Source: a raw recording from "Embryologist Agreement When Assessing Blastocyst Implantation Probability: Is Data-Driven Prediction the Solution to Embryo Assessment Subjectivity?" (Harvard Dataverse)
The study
Time-lapse recordings of single human IVF embryos were graded for implantation probability by embryologists and by a model, and three embryologists also gave morphology scores. There are no treatment or control groups.

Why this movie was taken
It is one recording of the collection made for that grading, not chosen for any particular event; its own grade and outcome are not given. It shows one living human embryo in a round microwell of a time-lapse incubator (EmbryoScope-type, inferred). Grey is label-free transmitted light at one focal plane, with no fluorescent marker; the large ring is the wall of the well. There are 465 frames, about 15 min apart (slightly uneven), from 0.6 h to 116.7 h on the instrument's clock; frame 100 = 25.3 h, 200 = 50.4 h, 300 = 75.4 h, 400 = 100.4 h. Clock zero is not stated (inferred: insemination). No stimulus or treatment is recorded; insemination method, culture conditions and pixel size are unknown. The compressed video was shrunk from 500 to 360 px with one fixed contrast and no registration, and the corner labels were blanked. Abrupt whole-field changes of position, focus or brightness are probably from the instrument or handling. Structures out of the focal plane may be missed.

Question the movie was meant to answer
How does this embryo's appearance change over the recording, what events can be seen, and when?

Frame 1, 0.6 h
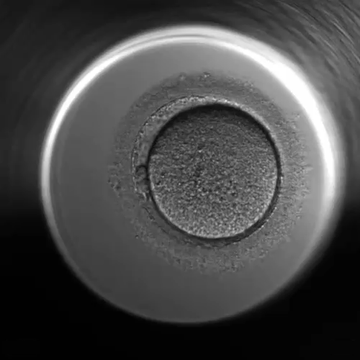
A single human egg, probably just inseminated, sits in its well as one large cell inside the zona pellucida, the glycoprotein coat that binds sperm and later holds the dividing cells together. Between coat and cell is the perivitelline space, wider on one side, where it holds granular material and a small rounded body that is probably the first polar body, the discarded half of meiosis I. The coat's ragged outer surface shows few attached cells, so most cumulus cells have apparently been stripped away.

In human eggs generally, sperm entry triggers calcium oscillations that release cortical granules and complete meiosis II, extruding a second polar body. Two pronuclei then form, and the first division follows at about a day. Maternal RNA and protein drive the early cleavages until the embryonic genome takes over around the four- to eight-cell stage; compaction and a blastocyst should follow by day five. The recording tests how far, and how regularly, this embryo follows that schedule.

At present the cytoplasm is evenly granular, with no pronuclei and no furrow, and its outline is smooth and round. This fits an egg in or just leaving metaphase II arrest, although neither the spindle nor a sperm can be seen, so fertilisation is unproven.

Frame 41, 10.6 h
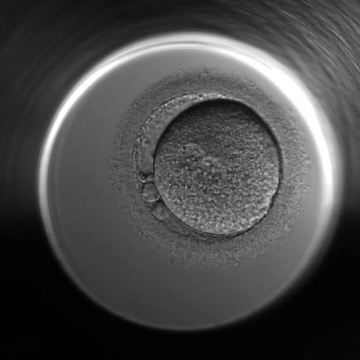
The egg has apparently resumed and finished meiosis and is building pronuclei, so it is behaving as an activated, probably fertilised zygote. Between 2.4 and 3.9 h a new small body bulges from the cell surface beside the presumed first polar body. Its timing and place fit the second polar body, which discards half the sister chromatids near the meiotic spindle. By 7.4 h two rounded bodies and a smaller one lie there; the extra one may be a fragment of the first polar body or may only have come into focus.

A pale patch appears in the cytoplasm by 7.4 h, on the side nearer these bodies. By about 9–10.6 h it resolves faintly into two adjoining rounded outlines, the one nearer the polar bodies holding small bright points that are probably nucleolar precursor bodies. These are most likely the two pronuclei, already side by side and moving toward the cell centre, in zygotes generally along microtubules of the sperm aster. Two are in view; a third out of focus cannot be excluded.

The cell also shrinks slightly, by about 3% in width, and its upper edge draws back from the zona, widening the perivitelline space, while its cytoplasm looks coarser as organelles probably redistribute.

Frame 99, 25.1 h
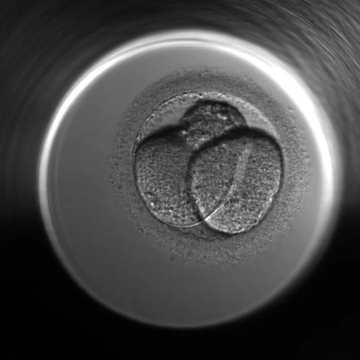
The zygote completes its first cell cycle and divides into two nearly equal blastomeres, confirming that it was activated and very probably fertilised. A pronucleus with nucleolar precursor bodies, the compact forerunners of nucleoli, is clear by 13.1 h. The pronuclei lie near the cell centre by 15.4 h, and at 20.4 h two overlapping outlines are still distinct, although a third hidden behind them cannot be excluded.

The pronuclei are fainter at 21.4 h and gone by 21.6 h, so their envelopes broke down within about one frame interval as the zygote entered mitosis. The cell, slightly angular until then, rounds up and its cytoplasm becomes more even, consistent with mitotic rounding of the cortex and dispersal of organelles. The parental chromosomes are then probably captured on the spindle, which is not visible. A single furrow indents both sides of the cell at 23.6 h, and two similar cells are separate by 23.9 h, about two hours after envelope breakdown.

A lumpy, granular mass then grows in the cleft between them: it is small at 24.1 h and by 25.1 h is wedged against both blastomeres, which have meanwhile slid over each other. Because it swells after one furrow has already made two cells, cortical blebbing or shed cytoplasmic fragments explain it better than a third cell from a three-way division; no nucleus is visible in it.

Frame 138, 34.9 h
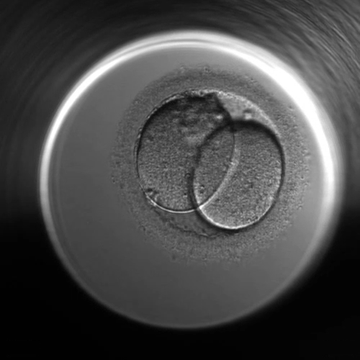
The embryo spends this interval as a two-cell embryo, and neither blastomere divides. The lumpy mass stops standing apart by about 25.6 h, when one blastomere's outline runs continuously around it to the zona; its coarse texture persists there. This fits transient bulging of that blastomere's cortex, or fragments drawn back after cytokinesis, although a small cell lying over or beneath the blastomere cannot be excluded. A few small bodies remain in the perivitelline space, probably polar bodies or residual fragments.

From 28.4 to 31.6 h the blastomeres meet along an uneven border, and darker mottling near the centre of one probably marks organelles gathered around a nucleus that cannot be resolved. In the other, a rounded patch with small bright points lies near the contact at about 32–33 h and then fades; it may be its nucleus or clustered organelles. Both cells are probably replicating DNA in this interphase. By about 33.5–34 h the mottling has gone, the cytoplasm is more even, and both cells have smoother, rounder outlines. Rising cortical tension, organelle dispersal and perhaps nuclear envelope breakdown before the second mitosis would explain this, but no furrow is visible by 34.9 h.

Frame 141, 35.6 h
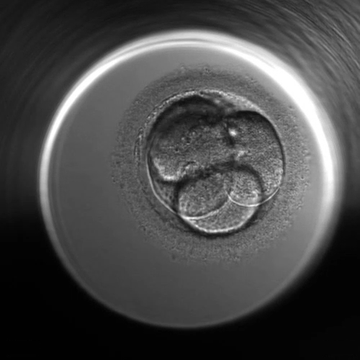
The embryo completes its second round of cleavage, going from two cells to apparently four between 34.9 and 35.1 h. No three-cell stage is caught, so both blastomeres divided within about one frame interval. Such synchrony suggests that their cell-cycle clocks, still run largely on maternal products, stayed closely matched after about 11 h as two cells. This supports reading the earlier smoothing as preparation for mitosis, and a count of four fits two cells, not three, beforehand, although one of the four is seen mostly as an arc behind the others.

The overlapping, non-planar arrangement implies that the two unseen spindles were probably differently oriented. By 35.6 h the nearest daughter has shifted toward the zona into former perivitelline space, as the cells repack and spread against each other.

One daughter's smooth edge becomes ruffled at 35.4 h and is partly smoother by 35.6 h, probably actomyosin-driven blebbing as its cortex relaxes after cytokinesis. The lumpy mass after first cleavage may have had the same cause. Small bright bodies between cells are probably fragments or polar bodies.

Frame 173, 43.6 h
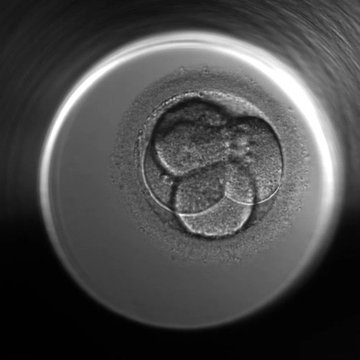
The embryo is in its third cell cycle, holding at four cells for about eight hours with no furrow or new cell visible. Its four overlapping outlines persist, supporting the earlier count and a roughly tetrahedral packing, with one blastomere deep behind the others. The blastomeres are probably replicating DNA, while embryonic transcription is known from other work to rise around the four- to eight-cell stage; no nuclei can be resolved here.

The ruffled daughter is smooth and rounded by 36.9 h and has drawn back from the zona, so its earlier outward shift was partly transient, as expected if its cortex was still settling after cytokinesis. From 38.4 h its border with the lower cell straightens, and the deep and right-hand cells also meet along a flatter border, probably as adhesion, including E-cadherin, spreads the contacts. The deep clefts between cells remain, so this is not compaction.

Small bodies between blastomeres persist, and others become visible in a cleft near the zona by 42.4–43.6 h; these are probably minor fragments or polar bodies, possibly just moved into focus.

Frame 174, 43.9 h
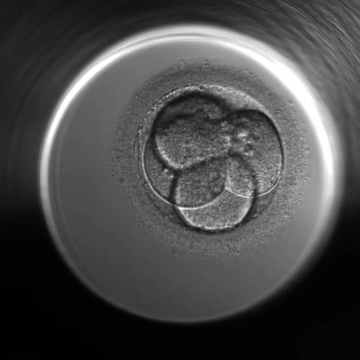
The embryo remains in its third interphase at four cells, and nothing in these roughly 15 minutes marks the start of another division. Embryo and well shift together, so this displacement is from the instrument or handling and not cell movement. The four outlines, the straight border between the near and lower blastomeres, and the deep clefts all keep their relative positions, with no furrow, rounding or new cell.

This stability suggests that the contacts formed since 38.4 h are holding, with adhesion and cortical tension probably close to balance, while DNA replication or growth in G2 may continue unseen. The small bodies between blastomeres and in the cleft near the zona persist, with only slight changes in appearance that could reflect drift or focus, so there is no sign of new fragmentation.

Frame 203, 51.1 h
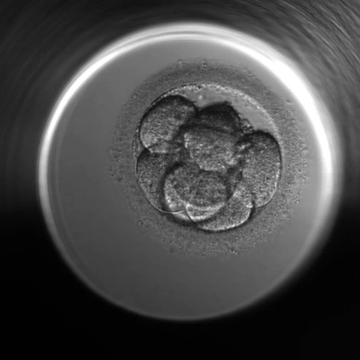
The embryo completes its third cleavage round, going from four cells to about eight. The four blastomeres hold their arrangement until 48.6 h, about 13.5 h after the second round; by 47.6–48.6 h the lowest cell's cytoplasm has become more even and its outline rounder, as before the earlier mitoses. That cell divides first, with two daughters lying side by side at 48.9 h. Several smaller cells replace the near and deep blastomeres between 49.1 and 49.6 h. The right-hand cell is still large at 50.1 h and has split by 50.4 h into a smooth lower daughter and an upper one that is lobed, then dark and ruffled by 51.1 h.

The divisions are therefore less synchronous than the second round, though spread over only about 1.5 h, so the cell-cycle clocks have drifted modestly. The lobes and ruffling probably reflect post-cytokinetic blebbing, with small fragments possible beside them. The daughters repack, opening perivitelline space above them, and deep clefts show that compaction has not begun. Overlap prevents an exact count.

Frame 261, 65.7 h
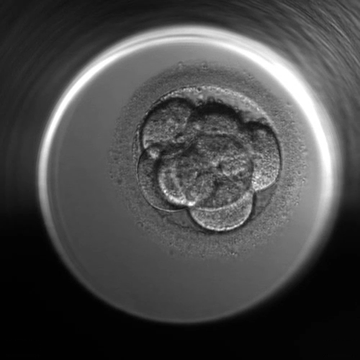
The embryo mostly pauses at about eight cells, with no clear fourth cleavage round in nearly 15 h. Five outer blastomeres stay traceable, and about three overlapping inner outlines support the higher earlier count. This long fourth cycle fits the interval when, in human embryos generally, the embryonic genome takes over from maternal products, although transcription cannot be seen here.

The ruffled daughter is smooth and domed by 53.6 h, supporting post-cytokinetic blebbing. By then the lower blastomeres have also drawn back from the zona, opening perivitelline space beside them, while the central cells shift and press together. From 58.4 h their shared borders become harder to follow, and by 65.7 h several meet at a branching junction. Growing E-cadherin adhesion and cortical tension would explain this as early contact tightening, but overlap or a hidden division could look similar. The deep outer clefts show that compaction is not established.

Small bodies persist in the left cleft and beside the upper cells, probably minor fragments or polar bodies.

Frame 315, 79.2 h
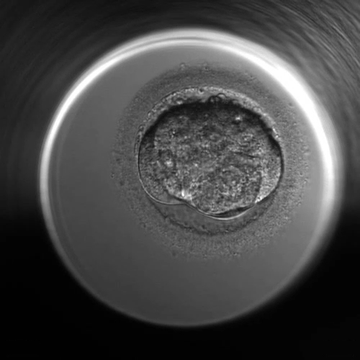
The embryo completes much of its fourth cleavage round and then compacts into a morula. A lower cell divides at about 69.9–70.1 h, the right-hand cell between about 70.9 and 71.4 h, and the large left central cell at about 72.1 h. By 74.7 h there are probably a dozen or more cells, so the round takes at least several hours and the cell cycles are less synchronous than before. The distinct, rounded cells at 70.2 h show that the contact tightening I suggested at 58–66 h was not lasting compaction; it was either reversible, as when cells round up for mitosis, or mere overlap.

Compaction itself is abrupt: separate cells and clefts at 74.7–75.2 h give way, through flattening outer edges at 75.7 h, to one mass with few readable borders by 76.2 h. In human embryos, rising actomyosin tension at cell-free surfaces, with E-cadherin holding the contacts, is thought to pull cells together this way; neither is visible here. The mass draws away from the lower zona, widening the perivitelline space.

By 79.2 h it has spread sideways, and the left-hand cell still bulges but sits more flush, so it may be joining late or staying excluded. Polarity and inner–outer cell allocation probably follow, unseen. There is no cavity yet.

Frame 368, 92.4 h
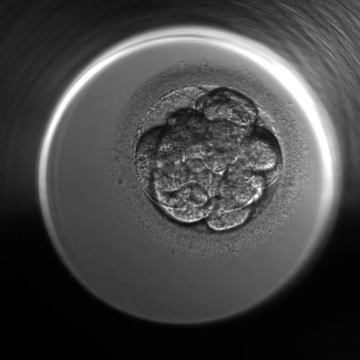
The morula gives up much of its compaction and returns to visibly separate, smaller cells. It is most consolidated around 80–82 h, when few borders are readable, although marginal cells, including the left-hand one, still bulge, so they never joined fully. Loosening starts by about 82–83 h, when a small lobe pushes into the lower perivitelline space; a second follows by 85 h, and by about 87 h deep clefts set off a large lower lobe. Many borders are readable at 90.2 h, and by 92.4 h rounded cells ring the mass, with one at the top set well apart.

This is probably a fifth cleavage round: in other embryos, dividing cells round up and loosen their contacts, and the outlines within the lower lobe at 90.2 h are smaller than the earlier blastomeres. No single division can be followed, so weakened adhesion or cortical tension without division remains possible. In one time-lapse series about 60% of 281 human morulae decompacted and recompacted at least once, with continuing cell division in about 29% of those [PMC9883889], so the event is common and division is not its only cause.

Round and lens-shaped outlines at 87.9–90.2 h could be cells, vacuoles or small fluid pockets, but no lasting blastocoel forms. The compaction at 76 h was therefore not final.

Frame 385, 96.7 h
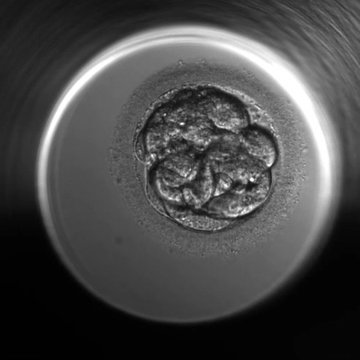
The embryo begins to re-spread its loosened cells and close some gaps, but it does not return to a compact morula. The domed top cell flattens broadly over the mass by 93.9 h, and the upper group then widens until, by 96.7 h, it fills much of the perivitelline space on its left. The small lower lobe also flattens into a crescent along the zona. Renewed adhesion, with cortical tension easing after division, would explain this spreading, although the cytoskeleton cannot be seen.

Elsewhere the cells keep rearranging: clefts deepen on both flanks, dividing upper and lower groups, and lower outlines change from frame to frame. Some divisions may continue, but none can be followed, so a fifth cleavage round remains only probable.

A large round outline in the lower right at 95.2 h is gone by 95.9 h, and lens-shaped outlines remain at 96.7 h. These could be cells or small fluid pockets from early ion-driven water transport, but no lasting blastocoel has formed.

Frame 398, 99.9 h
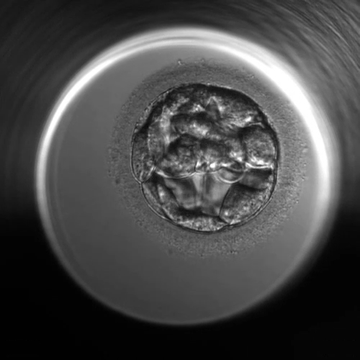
The embryo begins to cavitate, becoming an early blastocyst. A clear wedge opens between the lower cells at about 97.2–97.7 h, persists in every later view and widens until, by 99.9 h, pale space spans much of the lower half. Outer cells have probably sealed themselves with tight junctions and pump sodium inward, drawing water after it; neither is visible here. Faint partitions cross the space, so it may be several pockets still merging or one cavity crossed by stretched cells. Smaller clear gaps among the upper cells from 98.9 h fit fluid prying contacts apart, as in mouse embryos.

The upper perivitelline space narrows and the right flank cleft largely closes by about 98.9–99.4 h, as outer cells flatten along the zona like trophectoderm. The left-hand cell still bulges over a distinct notch at 99.9 h, so the outer layer is not yet smooth there. Rounded outlines bulging into the cavity are probably cell surfaces or blebs. Most remaining cells lie above it, but no inner cell mass is yet distinct.

Adhesion and sealing apparently sufficed for cavitation without a visibly compact morula.

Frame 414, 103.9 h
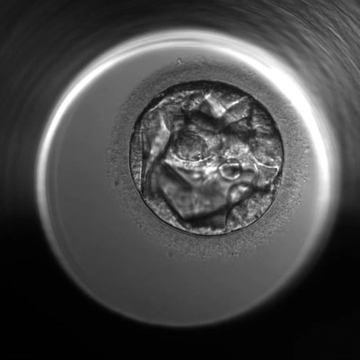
The embryo enlarges its blastocoel, and its outer cells now line nearly the whole zona. The wall to the right of the cavity is lost by 101.7 h, and the pillar dividing it thins to faint strands, still traceable at 103.7 h, so the lower space becomes one broad cavity crossed by little tissue. This supports the earlier idea of merging pockets, probably as fluid pressure pries open remaining contacts.

At 101.9 h several outer cells bulge separately and clefts indent both flanks, yet the cavity stays open, the embryo does not measurably narrow, and re-rounding follows by 102.4–103.2 h. This could be brief cortical contraction or a small leak. The notch below the left-hand cell, present throughout, shallows afterwards; by 103.9 h that cell sits flush and the embryo is about 5% wider than at 99.9 h, with little clear thinning of the zona.

Cells above the cavity may include the future inner cell mass, but angular gaps beside them leave its boundaries uncertain. A bulge from a lower-right outer cell at 103.9 h may be a bleb or a rounding cell.

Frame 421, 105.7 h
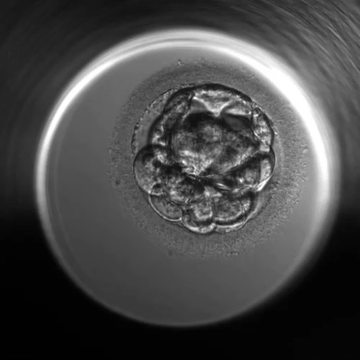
The blastocyst first organises around its blastocoel, then loses part of its fluid in an abrupt partial collapse. From 104.4 to 105.2 h the cells above the cavity gather into one broad, granular mass with a sharp lower edge, the best candidate yet for an inner cell mass, while flatter cells line the rest as presumptive trophectoderm. The lower-right bulge grows into a broad dome at 104.2 h and is flattened by 104.7 h, which favours a rounding, possibly dividing cell over a small bleb, although no daughters can be followed.

Loss begins by 104.9 h, when the embryo is about 3–5% narrower, its wall thicker and its cavity shallower. Between 105.4 and 105.7 h the broad lower space disappears, the lower wall cells round into separate lobes, and the embryo draws away from the zona at the upper left. Its outline then implies roughly 20–25% less volume than at 104.4 h, below the 50% that one time-lapse study requires before calling such an event a collapse [PMC6993169]. Fluid probably escaped through a transient junctional leak, perhaps opened by pressure, mitosis or actomyosin contraction. The central mass and clear pockets above it persist. Human blastocysts often contract or collapse and re-expand as junctions reseal.

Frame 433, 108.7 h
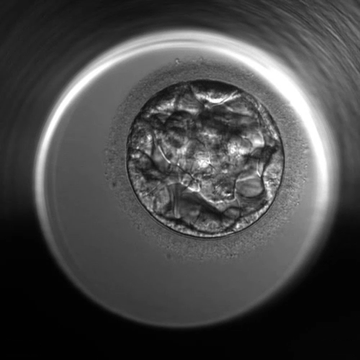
The blastocyst reseals and re-expands, so the loss of fluid was brief and reversible. By 106.2 h the rounded wall cells are already flattening against the zona, and by 107.2 h the outer layer lines almost all of it. This recovery of the wall within about 1.5 h suggests that tight junctions closed quickly while sodium pumping drew water back in; neither is visible. Refilling takes longer: the embryo regains its earlier width only at about 108.7 h, some 3 h after the collapse. It is then about 5% wider than the space inside the zona at collapse, so pressure is probably stretching the coat again, though thinning is slight at most.

The blastocoel returns as pockets rather than one broad space, with fine strands spanning the lower gap, probably stretched cell contacts or processes. The granular central mass spreads and acquires a ragged lower border after 106.2 h, leaving the inner cell mass less distinct than I described. Small round bodies along that border and in the cavity by 108.2 h could be blebs, fragments or extruded cells. Outer cells at the left bulge inward at 107.7 h, possibly rounding for division, without reopening the wall.

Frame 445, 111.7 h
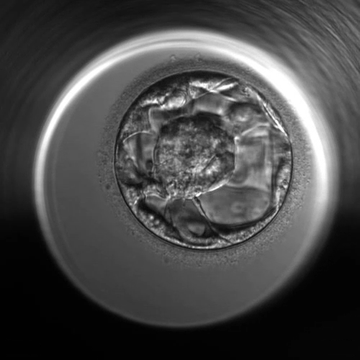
The blastocyst expands steadily and its inner cells consolidate into a compact inner cell mass. The embryo widens by about 13% in 3 h, roughly 45% in volume if spherical, without another collapse, so the outer layer is probably well sealed while ion pumping keeps drawing in water. The zona is now visibly thinner, supporting the earlier idea that pressure is stretching it.

The ragged central cells draw together: small bodies along the lower border become less distinct by 110.2–110.7 h, a cell bulging to the right is flattened into the mass by 111.7 h, and the mass is then rounded and sharply bounded. Stronger cell–cell adhesion and cortical tension would explain this, alongside epiblast and primitive endoderm sorting, which cannot be seen.

Clear fluid now surrounds the mass in this view, so its broad attachment probably lies above or below focus. Walls and strands still link it to the stretched trophectoderm; the lower-right one thins to a fine tether, probably a drawn-out contact or cytoplasmic string.

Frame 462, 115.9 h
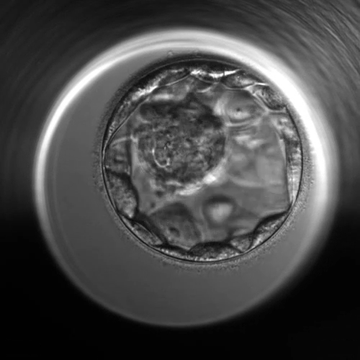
The blastocyst becomes fully expanded, with its inner cell mass still compact and no collapse or hatching. It widens by another 13% or so in 4.2 h, again about 45% in volume if spherical, and the zona thins markedly, so the trophectoderm seal is probably holding while ion pumping draws in water.

Stretching also breaks links across the blastocoel. The lower tether has recoiled to a short spike on the inner cell mass by 112.4 h, and no spike is seen by 114.4 h, which supports a drawn-out contact or process under tension. A rounded cell beside the mass at 112.4 h is not distinct by 113.2 h; it may have joined the mass, flattened or left focus.

The mass shifts toward the upper-left wall and its edge softens by 115.9 h, probably as its attachment is carried outward and out of focus. Trophectoderm cells now form a thin, scalloped epithelium, bulging where nuclei probably lie. A round body low in the cavity at 115.9 h could be a rounding wall cell or bleb.

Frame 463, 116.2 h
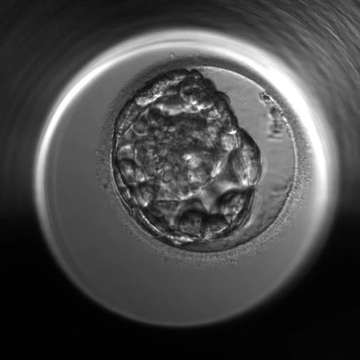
The blastocyst collapses abruptly for a second time, within about 15 minutes, losing roughly half its volume, about twice the fractional loss of the first event. The right-hand trophectoderm pulls far from the zona and folds into thick, crowded lobes, while the left wall stays close to the coat. Blastocoel fluid has probably leaked through junctions opened by pressure, a dividing cell or actomyosin contraction, so the seal I inferred has failed at least briefly; no breach is visible.

The zona shrinks by about 8% in diameter, which shows that internal pressure had been stretching it elastically. It appears unbroken, so this is not hatching. Expelled fluid probably fills the widened perivitelline space, where small bodies left on the zona may be fragments, excluded cells or polar-body remnants.

The inner cell mass keeps a broadly rounded outline, now crowded by the wall, and a cavity remnant persists beside it. After the earlier, milder event the wall recovered within about 1.5 h and the full width within about 3 h, so collapse alone does not indicate degeneration.

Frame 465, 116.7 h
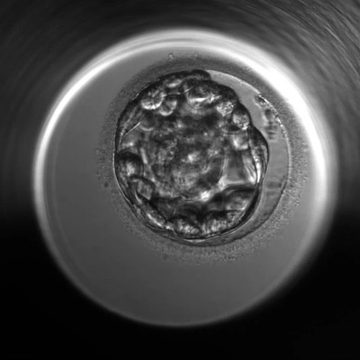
The collapse has stopped, and the blastocyst begins to re-round within half an hour, with little clear gain in volume. Its caved-in right wall moves back toward the zona and smooths, making the embryo about 4% wider but slightly shorter. Trophectoderm cells are probably re-spreading as junctions reseal; renewed ion pumping may be starting, but refilling is not yet established.

The zona shrinks by roughly another 4–5% in diameter, so its recoil was not finished at 116.2 h. Much of the narrowing of the perivitelline space therefore comes from the coat, as expelled fluid probably seeps out through this porous matrix.

The rounded inner cell mass persists, and the pocket beside it stays open between it and a thinner right wall. Rounded outlines along the upper wall are probably contracted trophectoderm cells or blebs. The recording ends with a partly collapsed, unhatched blastocyst, so full re-expansion and viability remain unknown.

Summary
A fertilised human egg divides on maternal supplies, activates its own genome, then builds a sealed epithelium that pumps fluid into a blastocoel. Here a presumed second polar body appeared by 3.9 h. Two adjoining pronuclei could be made out from about 9–10 h, were clear by 13.1 h and were gone between 21.4 and 21.6 h. One furrow at 23.6 h gave two similar cells by 23.9 h; there were four cells by 35.1 h and about eight by 50.4 h. After a long pause, divisions from about 70 h preceded compaction by 76.2 h. The morula loosened from about 82–83 h, probably during a fifth cleavage round, and was visibly separate cells at 92.4 h.

A lasting cavity opened at about 97.5 h, and its pockets largely merged by about 102 h. The blastocyst partly collapsed by 105.7 h, losing perhaps a quarter of its volume; its wall recovered within about 1.5 h and its width within about 3 h. It then gained a compact inner cell mass by 111.7 h and full expansion by 115.9 h. It collapsed again at 116.2 h, losing about half its volume, and was re-rounding, unhatched, at 116.7 h. Tight junctions and ion pumping are inferred.

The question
The movie answers the question clearly for the main stages: one cell (0.6 h), four cells (43.6 h), a loosened morula (92.4 h), and a blastocyst that partly collapses (105.7 h) and later ends partly collapsed (116.7 h). Pronuclear disappearance, the first and second cleavages and the second collapse are each dated to about one 15-minute interval. The third round spans about 48.9–50.4 h, and the first collapse builds from 104.9 h to an abrupt step at 105.4–105.7 h.

The answer is only partial for exact cell numbers beyond four, most later divisions, pronuclear number and the inner cell mass boundary, because cells overlap in one focal plane. Hatching was not seen. One ungraded embryo cannot show whether any event predicts implantation.

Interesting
1. The morula decompacted from about 82 h, yet cavitated without becoming visibly compact again. Decompaction is common: about 60% of morulae in one series decompacted and recompacted, about 29% of these with continuing division [PMC9883889]. Here division may have loosened contacts while junctions kept enough seal. The loosening is clear; its cause is uncertain. Live membrane, DNA and junction labels in donated research embryos, with a tracer-exclusion test, could separate division from weakened adhesion.

2. The zona recoiled in two steps by 116.7 h, but still measures roughly 20% wider inside than in the first day. It may be viscoelastic or lastingly remodelled, though the blastocyst still presses on one side. The residual stretch is fairly certain, its cause not. Following the coat longer after collapse, and micropipette aspiration before and after expansion, would test this.

3. A lumpy mass swelled from the cleft just after an apparently normal two-way first cleavage (24.1–25.1 h) and was enclosed by one blastomere's outline by about 25.6 h. It was probably blebbing or fragment resorption rather than a third cell. My confidence is fairly good, because two cells had already separated before it grew and the next count was four. Membrane and chromatin imaging through several focal planes would decide.

